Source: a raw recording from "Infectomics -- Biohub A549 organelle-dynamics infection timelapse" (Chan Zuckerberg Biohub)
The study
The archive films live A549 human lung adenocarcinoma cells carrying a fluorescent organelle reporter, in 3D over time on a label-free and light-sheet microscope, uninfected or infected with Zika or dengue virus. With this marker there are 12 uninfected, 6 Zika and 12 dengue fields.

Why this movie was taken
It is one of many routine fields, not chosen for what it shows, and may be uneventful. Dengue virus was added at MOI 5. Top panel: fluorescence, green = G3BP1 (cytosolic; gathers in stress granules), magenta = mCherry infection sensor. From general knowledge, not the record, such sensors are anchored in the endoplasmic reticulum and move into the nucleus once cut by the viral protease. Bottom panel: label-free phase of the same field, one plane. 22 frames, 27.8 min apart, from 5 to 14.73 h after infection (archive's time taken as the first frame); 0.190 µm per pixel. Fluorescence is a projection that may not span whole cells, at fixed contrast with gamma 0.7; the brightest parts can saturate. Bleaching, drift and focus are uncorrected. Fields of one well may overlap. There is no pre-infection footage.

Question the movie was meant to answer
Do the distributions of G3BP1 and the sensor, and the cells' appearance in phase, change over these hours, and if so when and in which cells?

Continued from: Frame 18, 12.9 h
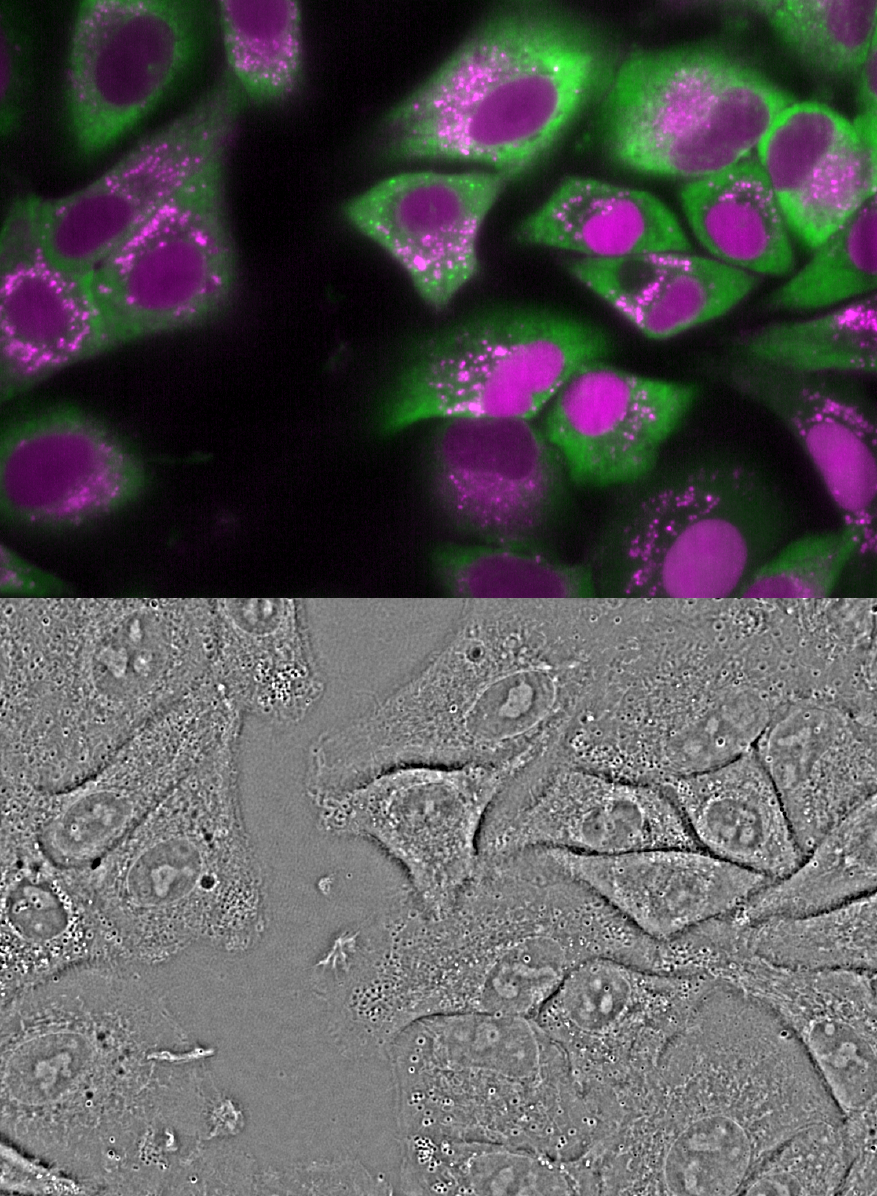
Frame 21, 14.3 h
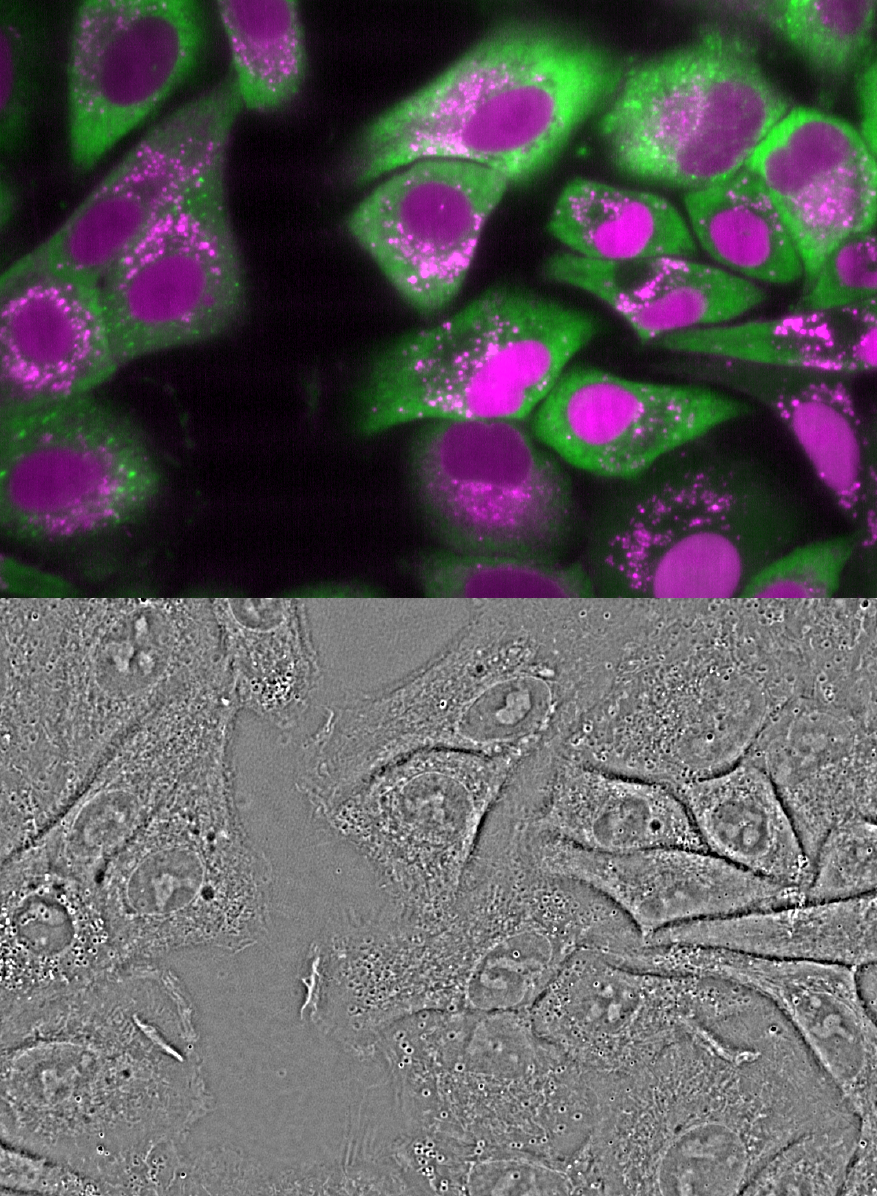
G3BP1 condensation spreads from cell to cell and reverses in one of them, so it behaves like brief, unsynchronised stress-granule episodes. The gap-edge cell's puncta become fewer and in part coarser at 13.3 h, sparse at 13.8 h and absent at 14.3 h, so they lasted roughly an hour to an hour and a half and then dissolved. Its concave sides also fill out again, so the contraction was reversible. Meanwhile the left-hand second-division daughter fills with puncta from 13.3 h and keeps them for all three time points, as brighter clumps form. Puncta start in the isolated cell across the gap at 13.8 h and are abundant by 14.3 h, when one cell of the group above it also fills with them; its immediate neighbours stay smooth. Such switching fits PKR turning translation off and phosphatases restoring it, but neither is reported here.

The cells with puncta have lower nuclear sensor than the brightest cells, though theirs is rising too. The third-division sisters are brightest, and the elongated one rises further; the adjoining cell has climbed to about four times its 5.0 h level, level with the small neighbour. The first-division daughter touching the elongated sister stays much dimmer. Sisters and triangular cell remain without clear granules, which would fit restraint of granule assembly by dengue. One sister stretches into a tapered shape, so it remains motile.

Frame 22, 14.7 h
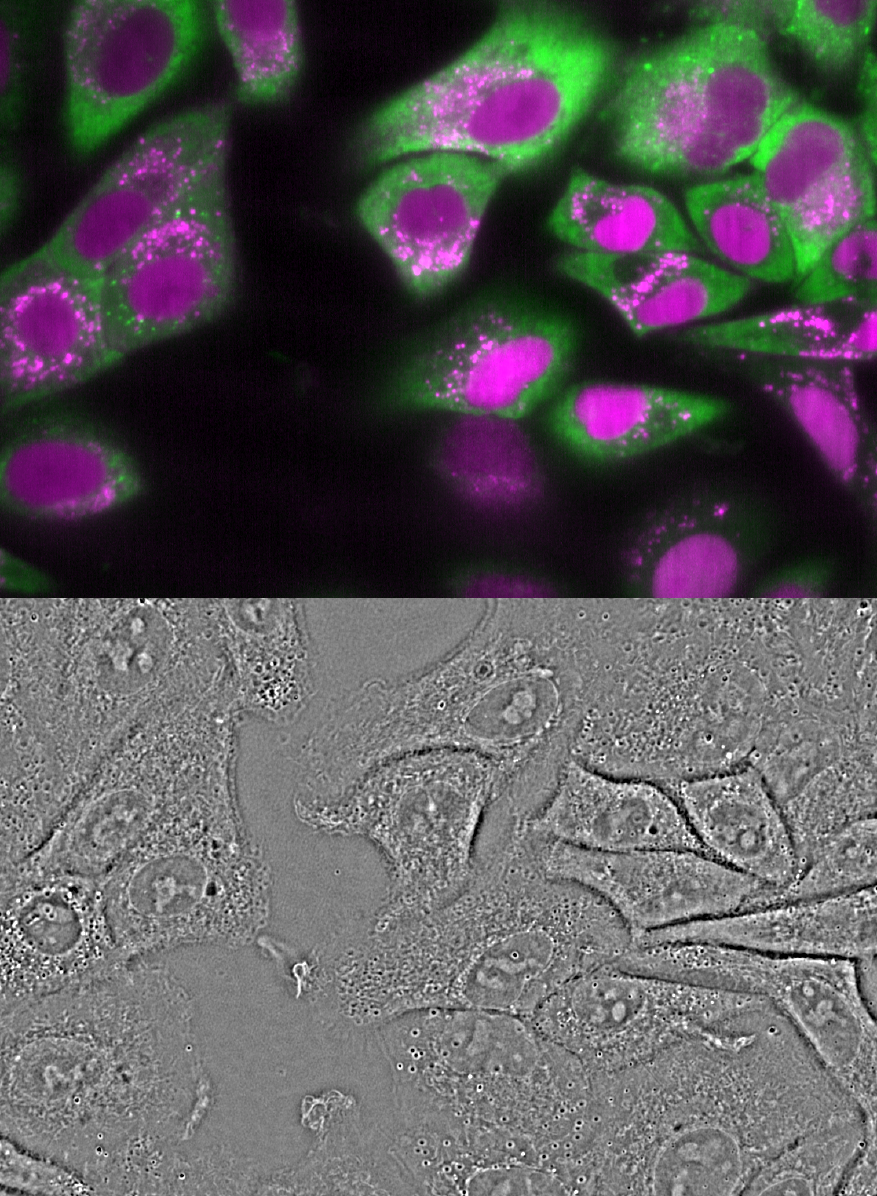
The cells remain spread and attached, and G3BP1 condensates persist in some of them. The second-division daughter still holds puncta, its fourth time point with them, and the cell above the isolated one keeps them for a second time point; the top-edge cell also still shows some. The isolated cell loses most of its puncta. Thin margins and the flattest cells fade in fluorescence while phase shows those cells still in place, so the fluorescence slab has probably moved higher above the substrate; the isolated cell's loss could be dissolution or that shift. The shift cannot create the puncta that remain, so a stress-granule-like response in a minority of cells is the better reading.

The third-division sisters, the triangular cell and the low-G3BP1 cells keep strong nuclear mCherry without clear granules, and the adjoining cell rises further. The dim nucleus touching the elongated sister now blurs, but it was sharp and dim at 14.3 h, so the cell-to-cell difference still stands. Uninfected cells filmed the same way keep dim nuclei throughout, so viral protease activity is now the most likely source, although infection of each cell is not shown directly.

The gap-edge cell, smooth again, pulls in its lower side, leaving a narrow protrusion into the gap, fitting repeated cycles of protrusion and retraction. No cell shows evident death by 14.7 h.

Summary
Dengue copies its RNA at the ER, where its protease could cut the sensor and release mCherry to nuclei. G3BP1 stays diffuse unless stalled mRNAs draw it into condensates. At 5.0 h, these A549 cells hold smooth cytoplasmic G3BP1, perinuclear mCherry puncta and dim nuclei. Three divisions are complete by 6.9, 7.8 and 10.1 h, and a fourth, cut by the top field edge, probably by 10.1 h, so the cell cycle is not broadly blocked. Nuclear mCherry rises cell by cell: a low-G3BP1 cell has doubled by 7.8 h, and the triangular cell and the third-division mother by 8.7 h, the mother before mitosis. Her daughters go on to be the brightest cells. From about 12 h most other nuclei rise too; the adjoining cell ends more than fourfold up. Puncta persist, so they do not visibly empty. From 12.4 h, five cells form G3BP1 puncta at different times, and one clears them within about 1.5 h. Cells extend and retract protrusions around the gap, with no evident death.

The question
Largely answered. The sensor changes first, from about 7-9 h in some cells and after 12 h in most. Nuclei in three uninfected fields of one well show no such gain over the same hours, while another field of this dengue well does, so acquisition drift or plain sensor accumulation is unlikely. The timing matches an ER-anchored dengue protease reporter that began entering nuclei at about 8 h, with no rise in mock-infected cells (PMC9640912). Protease cleavage is the best explanation, though infection of each cell is not shown directly. G3BP1 changes later, in a minority: the top-edge cell (12.4 h), the gap-edge cell (12.9 to 13.8 h), a second-division daughter (13.3 h to the end), the isolated cell (13.8 h) and one cell above it (14.3 h). Such granular cells were not seen in the uninfected fields. Phase shows division, respreading and motility, but no clear cytopathic change.

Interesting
1. Sisters share sensor fate. Both third-division daughters become the brightest cells, after a mother whose nucleus had already doubled; the first-division daughter and both second-division daughters stay much dimmer. Active infection inherited from the mother could explain this, and division alone does not. Confidence is high for the pattern, moderate for the cause. Track lineages in more fields, then stain for NS3 or double-stranded RNA.

2. G3BP1 puncta and strong nuclear sensor fall in different cells. All five cells with puncta had low to moderate nuclear mCherry when these formed, and the brightest cells stayed smooth. Cells that sense viral RNA early may stall translation and hold back viral protein, or established infection may restrain condensation; chance is possible with five cells. A transient wave would be easy to miss in fixed samples: one dengue study fixed at 24 h saw no increase in stress granules (PMC4081823). The puncta might instead be RNase L-dependent bodies (PMC7008361). Confidence is high that puncta form, low for the cause. Image every few minutes, stain eIF3 and phospho-eIF2α, and test PKR and RNase L knockouts.

3. The adjoining cell keeps a rounded region beside its nucleus, depleted of both reporters, from 5.0 to 14.7 h. This is probably a large vacuole, though an engulfed body is possible. Confidence is moderate that it is real. Membrane, lysosome and DNA dyes in 3D would identify it.

